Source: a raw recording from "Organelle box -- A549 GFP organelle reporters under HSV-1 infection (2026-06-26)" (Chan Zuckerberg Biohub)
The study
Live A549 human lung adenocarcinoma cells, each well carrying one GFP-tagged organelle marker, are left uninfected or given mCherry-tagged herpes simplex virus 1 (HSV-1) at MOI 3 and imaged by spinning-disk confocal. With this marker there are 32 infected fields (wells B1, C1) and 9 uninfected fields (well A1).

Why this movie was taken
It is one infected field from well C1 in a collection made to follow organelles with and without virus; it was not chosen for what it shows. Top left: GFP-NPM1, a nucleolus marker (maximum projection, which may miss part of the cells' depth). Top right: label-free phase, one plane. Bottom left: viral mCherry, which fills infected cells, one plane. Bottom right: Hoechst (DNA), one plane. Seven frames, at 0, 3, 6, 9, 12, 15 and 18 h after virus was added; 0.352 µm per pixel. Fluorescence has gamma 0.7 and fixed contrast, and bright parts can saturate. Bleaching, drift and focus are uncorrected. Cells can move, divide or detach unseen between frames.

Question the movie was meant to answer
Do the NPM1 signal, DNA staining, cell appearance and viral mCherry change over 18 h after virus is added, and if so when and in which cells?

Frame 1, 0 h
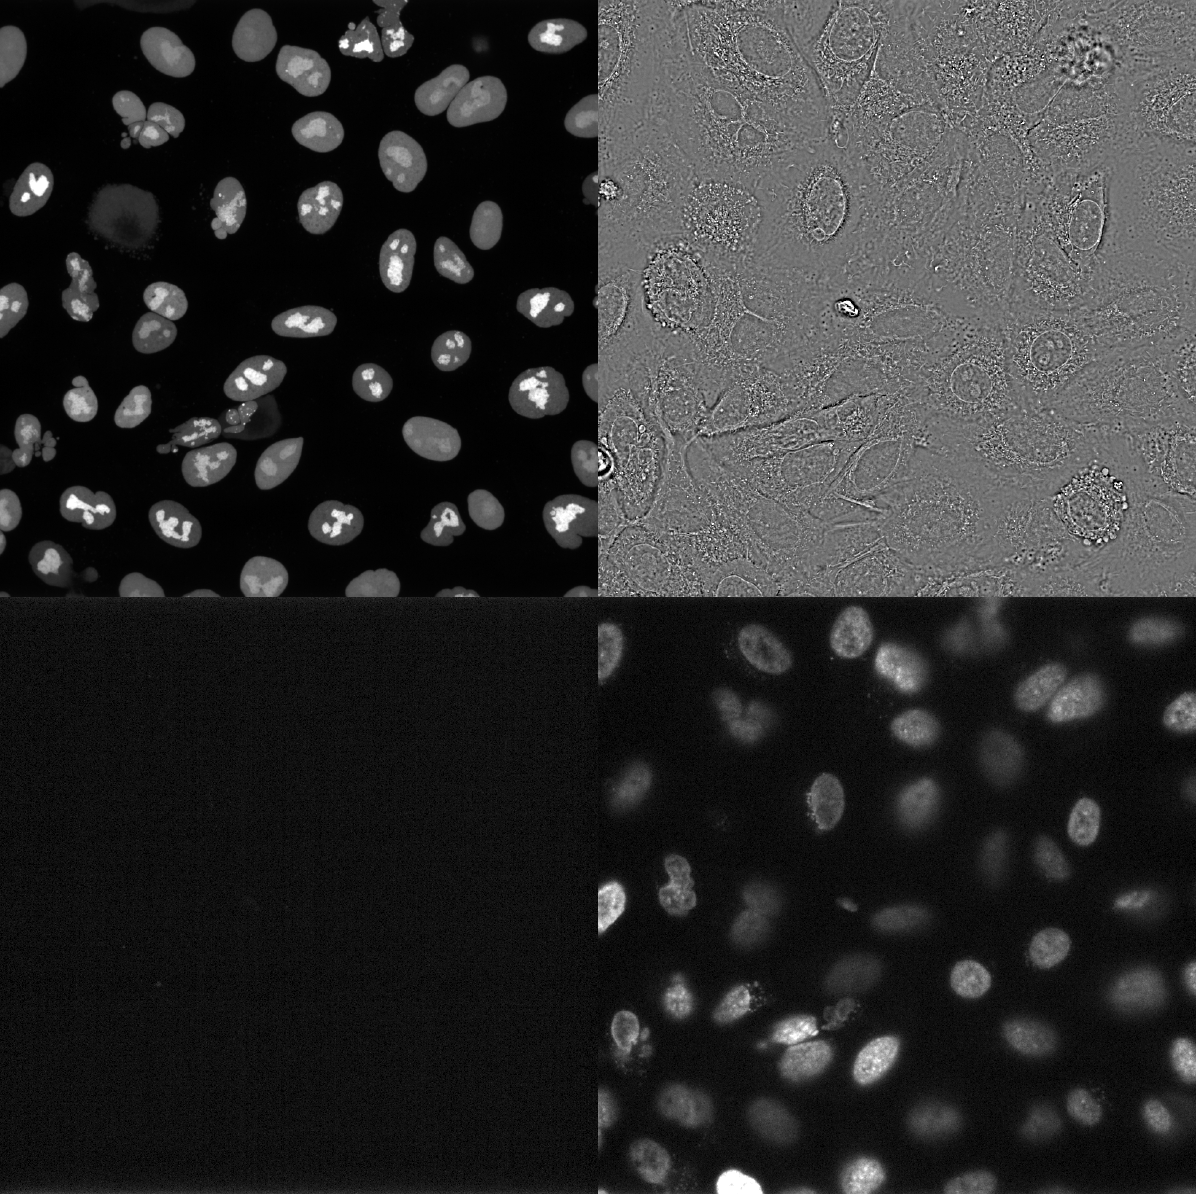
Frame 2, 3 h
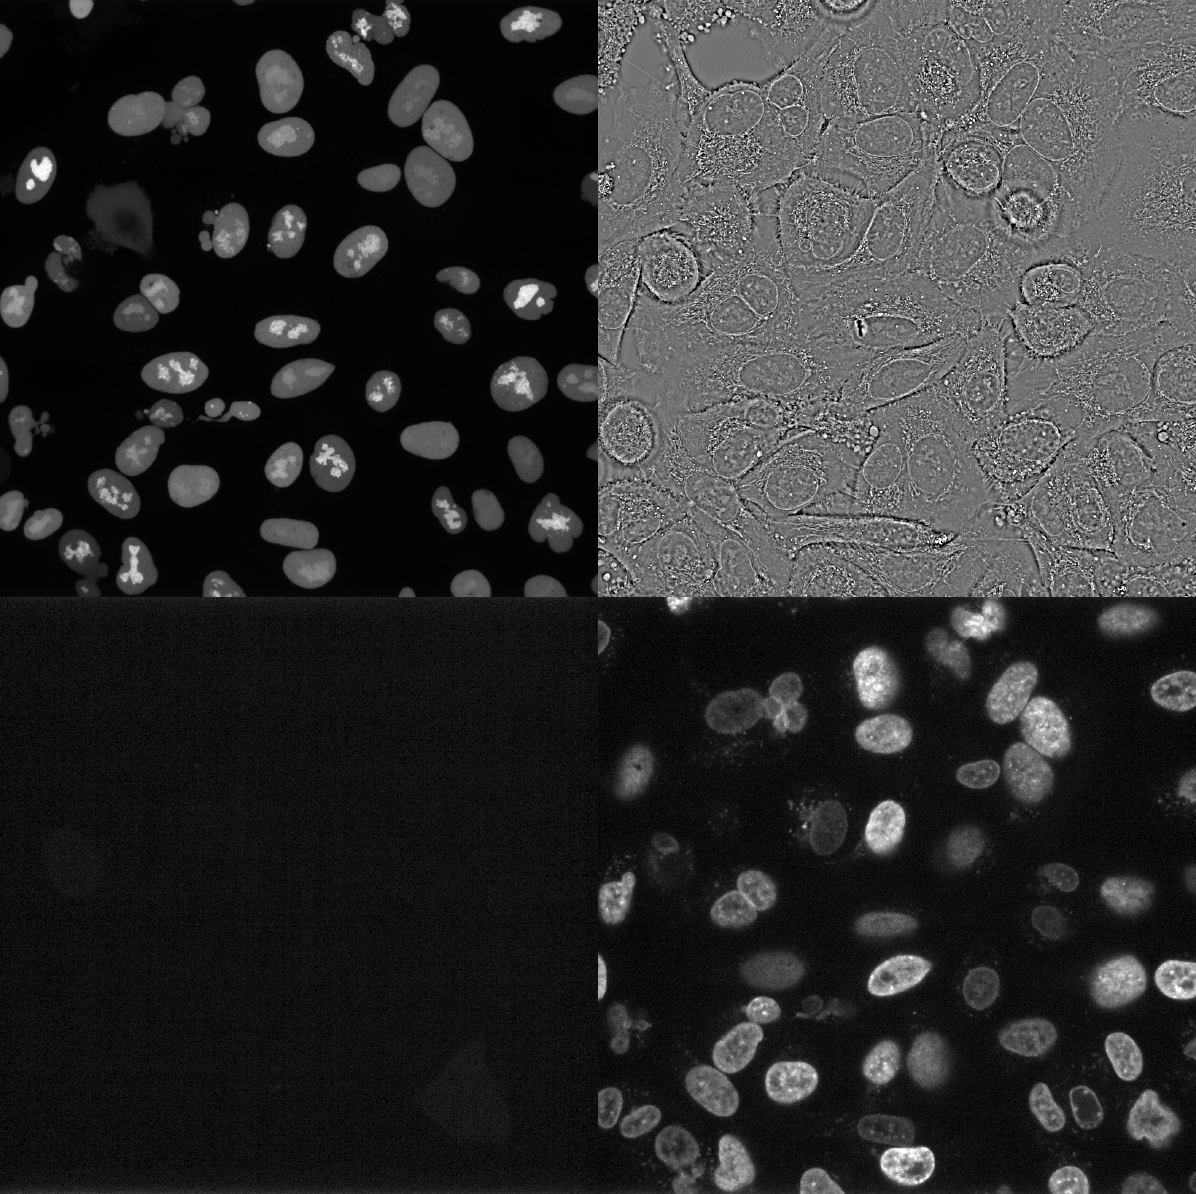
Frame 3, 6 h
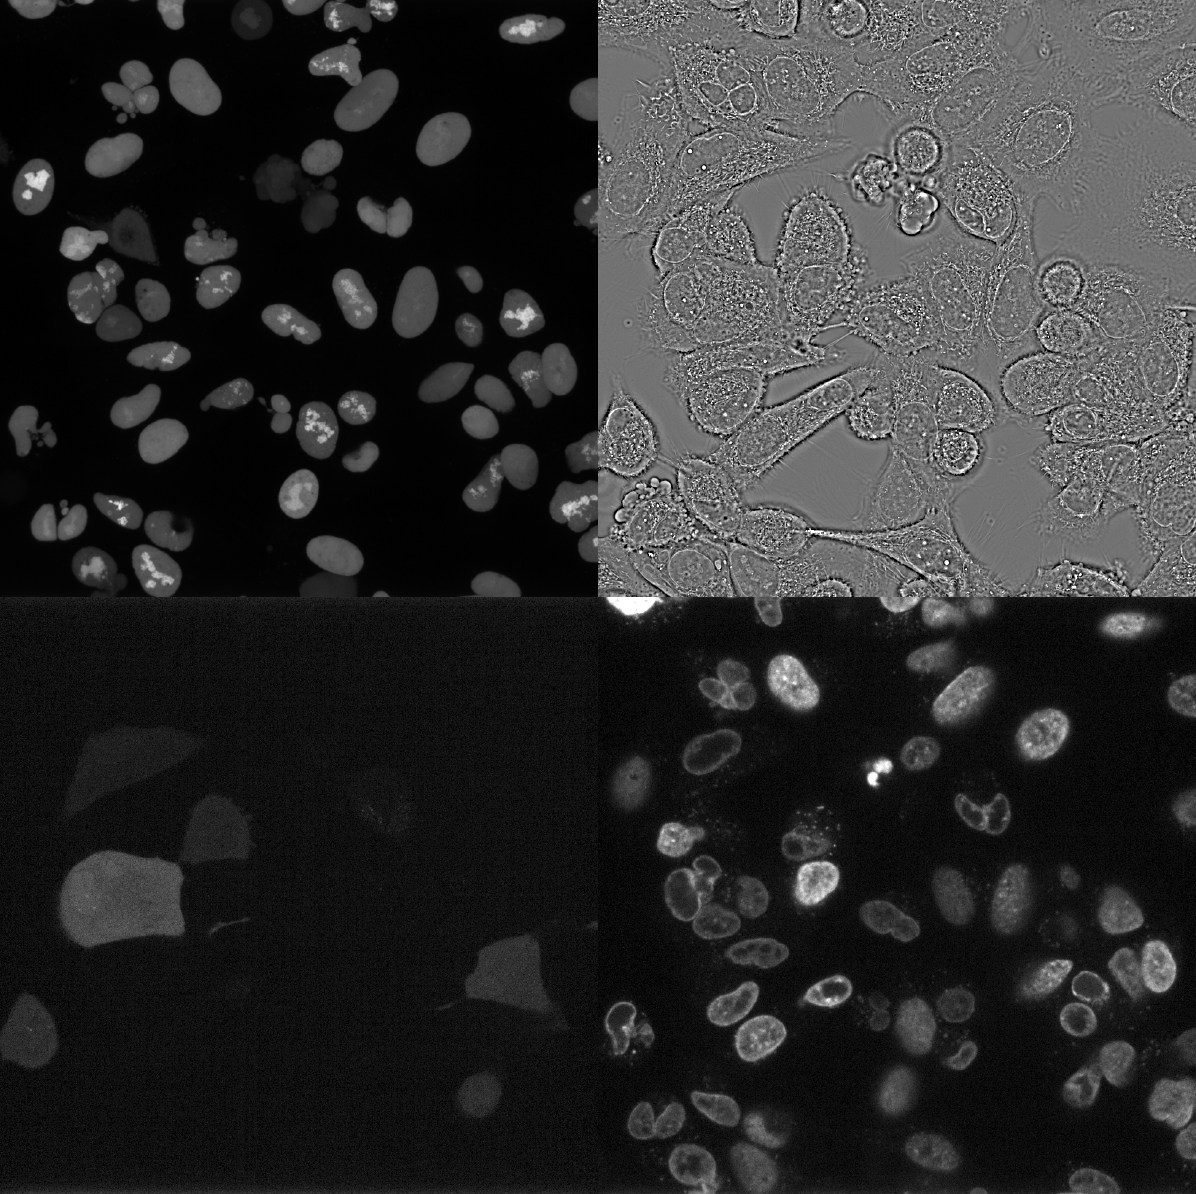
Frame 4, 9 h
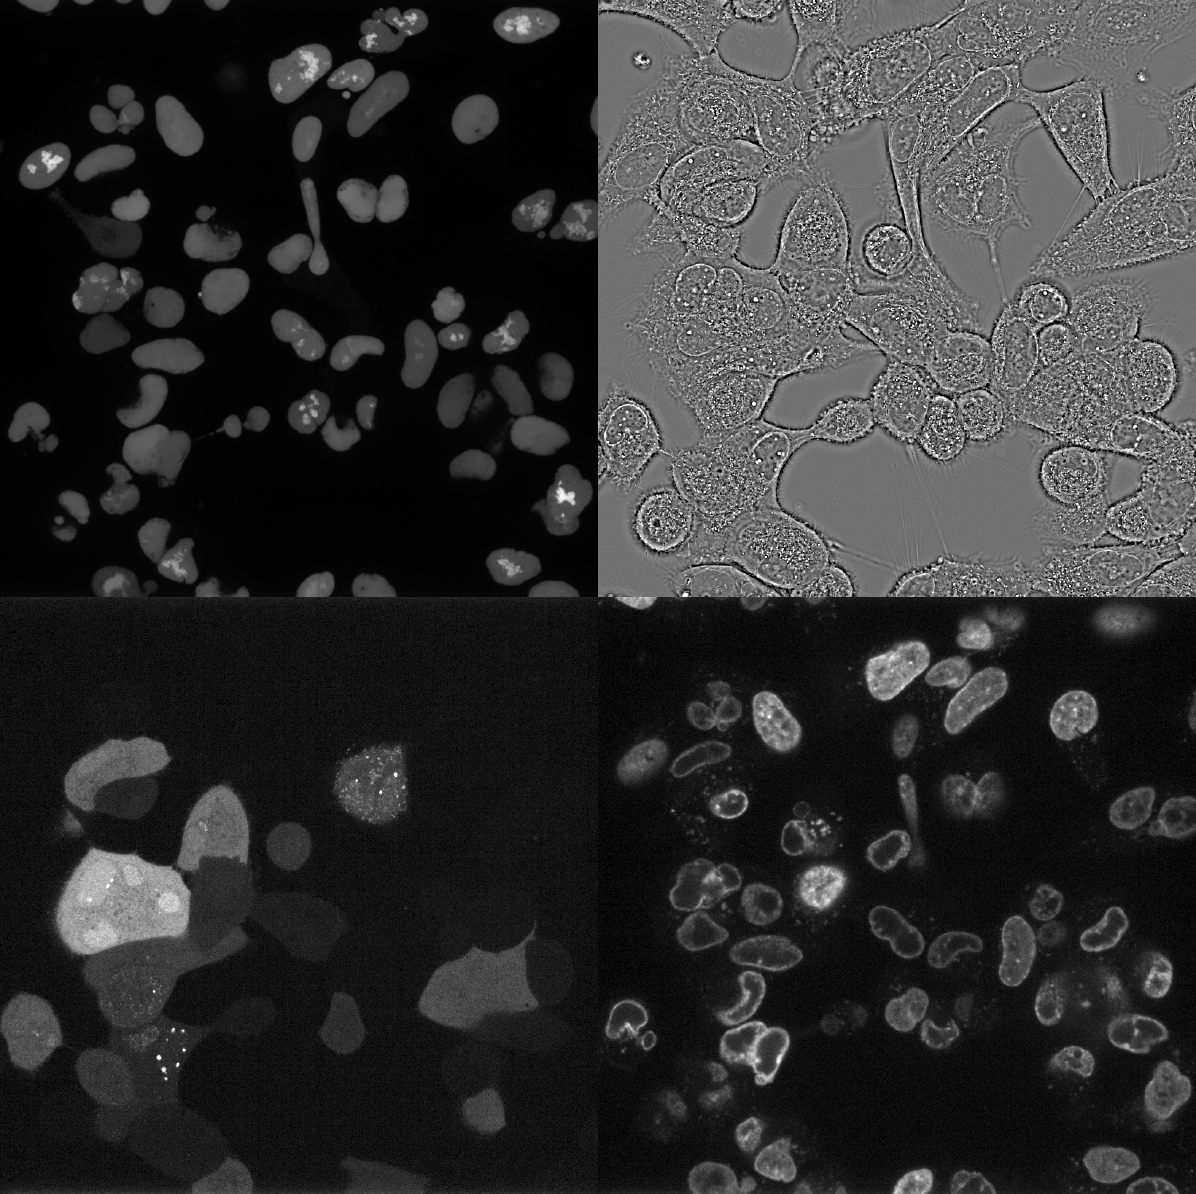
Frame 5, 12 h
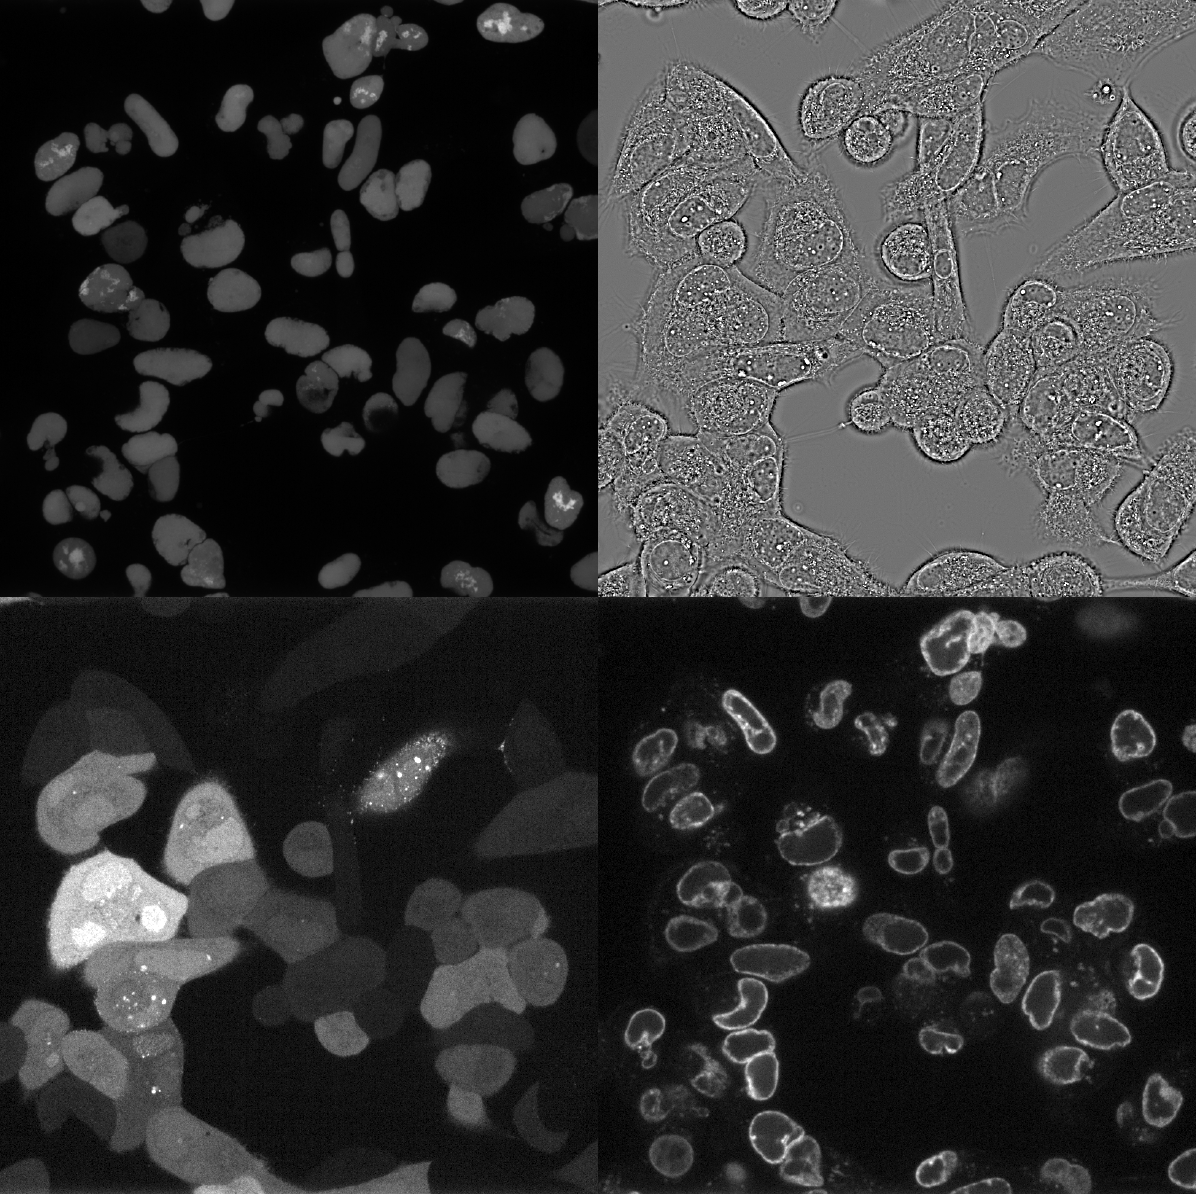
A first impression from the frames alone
Nucleoli roughen and dim across the layer before viral mCherry is detectable. Seen: by 3 h many compact NPM1 bodies are rougher and dimmer, although mCherry is barely detectable in only two cells. The earlier measurements show strong nucleoli falling from 82% to 59% of nuclei, a fall absent from uninfected comparison fields. Inferred: incoming virion proteins, immediate-early expression below reporter detection, or a stress response to the inoculum could act first. UL24-dependent redistribution is known, but whether it acts this early here is not shown.

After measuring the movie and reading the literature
Nucleoli dim hours before the viral reporter appears
Three hours after herpes virus was added, the tagged protein NPM1 had dimmed in the nucleoli of 73 of 93 followed nuclei that did not yet show the virus's red marker, against 5 of 34 in uninfected fields, but without a virus-free or inactivated-virus inoculum the cause is untested.

What is missing comes first. There is no mock or inactivated inoculum, no immediate-early stain, no raw stack, and the comparison is two infected wells against one uninfected well. Cause is therefore untested.

What is seen is that NPM1 dims in nucleoli by 3 h, before viral mCherry is visible. Among followed mCherry-negative nuclei, the nucleolar peak fell more than 15% in 73 of 93 from four infected fields and 5 of 34 from two uninfected fields. The median fall is about 26% against about 4%, and holds when nuclei are linked by position alone. Shuffled links also give many falls, so part of that count reflects a whole-field shift, and C_1_14 is the weakest field. The bright NPM1 area shrinks in all four infected fields and in neither uninfected one.

Two parts of the first reading do not hold fully. Its threshold count also drops in uninfected fields and does not drop in B_1_15. Roughening, visible in some nuclei, is not measurable in the main movie, though it is in the other three infected fields; infected nucleoli were already rougher at 0 h.

The raw data's handling is unlikely to produce the dimming. It persists where GFP edges stayed sharp, and nuclear area does not track it; clipping at 0 h would hide a fall. A projection that misses part of the nucleus is not excluded. Nor is this shown to be redistribution: nucleoplasm does not rise and summed projected signal falls, so loss of NPM1-GFP may contribute.

Early infection with a late reporter is the best explanation: most nuclei turn mCherry-positive by 18 h, ICP0 is visible at 2-3 h in another HSV-1 study, and contrast goes on falling. Against it, the size of the fall does not predict later mCherry and its link to Hoechst rim change is not significant within fields. Inoculum or well effects and incoming particles remain open.

No paper comes with the record. UL24-linked redistribution of NPM1/B23 by HSV-1 is known. The nearest paper says B23 is not markedly affected until after 8-14 h. What is left as new is an earlier, partial fall in live cells, which need not conflict. CDK9 inhibition disperses nucleolin in 2-3 h, a lead to ICP22, but Ser2P loss is minor at 6 h in one study. Mock, UV-inactivated, UL24-null and ICP22-null virus, imaged every 15 min to 4 h with ICP4 staining, would decide.

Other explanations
1. Inoculum, medium change or well-specific stress (about 22%): no mock inoculum, one uninfected well; for it, most nuclei change at once, size does not predict mCherry, and infected nucleoli already differed at 0 h. Against: no recovery by 18 h.
2. Incoming virion proteins without new expression (about 9%): fits speed and breadth; untestable here.
3. Focus, bleaching, saturation or projection (about 4%): fall persists in mCherry-negative nuclei with undiminished GFP edges (-0.37 to -0.45, n=5-17 per field; uninfected -0.07, 0.00). Bleaching should also dim nucleoplasm and hit uninfected fields; nucleoplasm did fall -0.13 to -0.16 in three infected fields, less than the peak, so some general NPM1-GFP loss contributes. Saturation clips 0 h and understates dimming, but can exaggerate roughening by eye. A projection not spanning the cell could lose signal if cells changed height; nuclear area hardly changed and did not track the fall (p 0.27-0.64), but without stacks this is not excluded.
4. Density: A_1_0 at 18 h has 37 nuclei with 92% strong nucleoli, against it.

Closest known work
Nearest: PMC2885023 (passages opened): HSV-1, HeLa, MOI 5, fixed, endogenous B23 (NPM1) antibody; says B23.1 'is not markedly affected until after 8-14 h p.i.', citing Calle 2008 (not opened). Left as new: a partial, quantitative NPM1-GFP fall (about 26%) by 3 h in live A549 before the reporter. It may be too small to count as 'marked', so it need not conflict.
PMC3019417 (opened): UL24 involved in and sufficient for B23 redistribution; no time course.
PMC10535440 (passages): UL24 at 9 and 18 hpi; cites Lymberopoulos 2011 for B23 dispersal (not opened).
PMC7948757 (passages): ICP0 reporter from 2-3 hpi; MOI 3 asynchrony; nucleoli not addressed in the passages returned.
PMC10723795 (passages): CDK9 inhibition disperses nucleolin within 2-3 h; drug, not virus.
PMC4169428 (term search found no nucleolar or hpi match; ICP22-CDK9 from its abstract) and PMC11876393 (passages, a check: only minor Ser2P reduction at 6 hpi).
PMC8810925 (passages): little change in Pol I transcripts in infected fibroblasts.

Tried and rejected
Strong-nucleolus threshold counts: falls in controls and none in B_1_15; replaced by paired measures. Perimeter-based roughness: no consistent difference. Position-plus-brightness linking rechecked by position only and against shuffled links: shuffled links also give many falls, so counts of individual nuclei carry population shift. Prediction of later mCherry: none, with sparse links. Hoechst mean at 3 h v later mCherry: rho -0.30 to -0.37, not pursued because Hoechst is one plane. Hoechst rim v NPM1 fall: pooled rho -0.35 over raw values weakened to -0.18, p=0.08 within fields, so not used as support. Paired roughness script crashed at the image border, corrected.

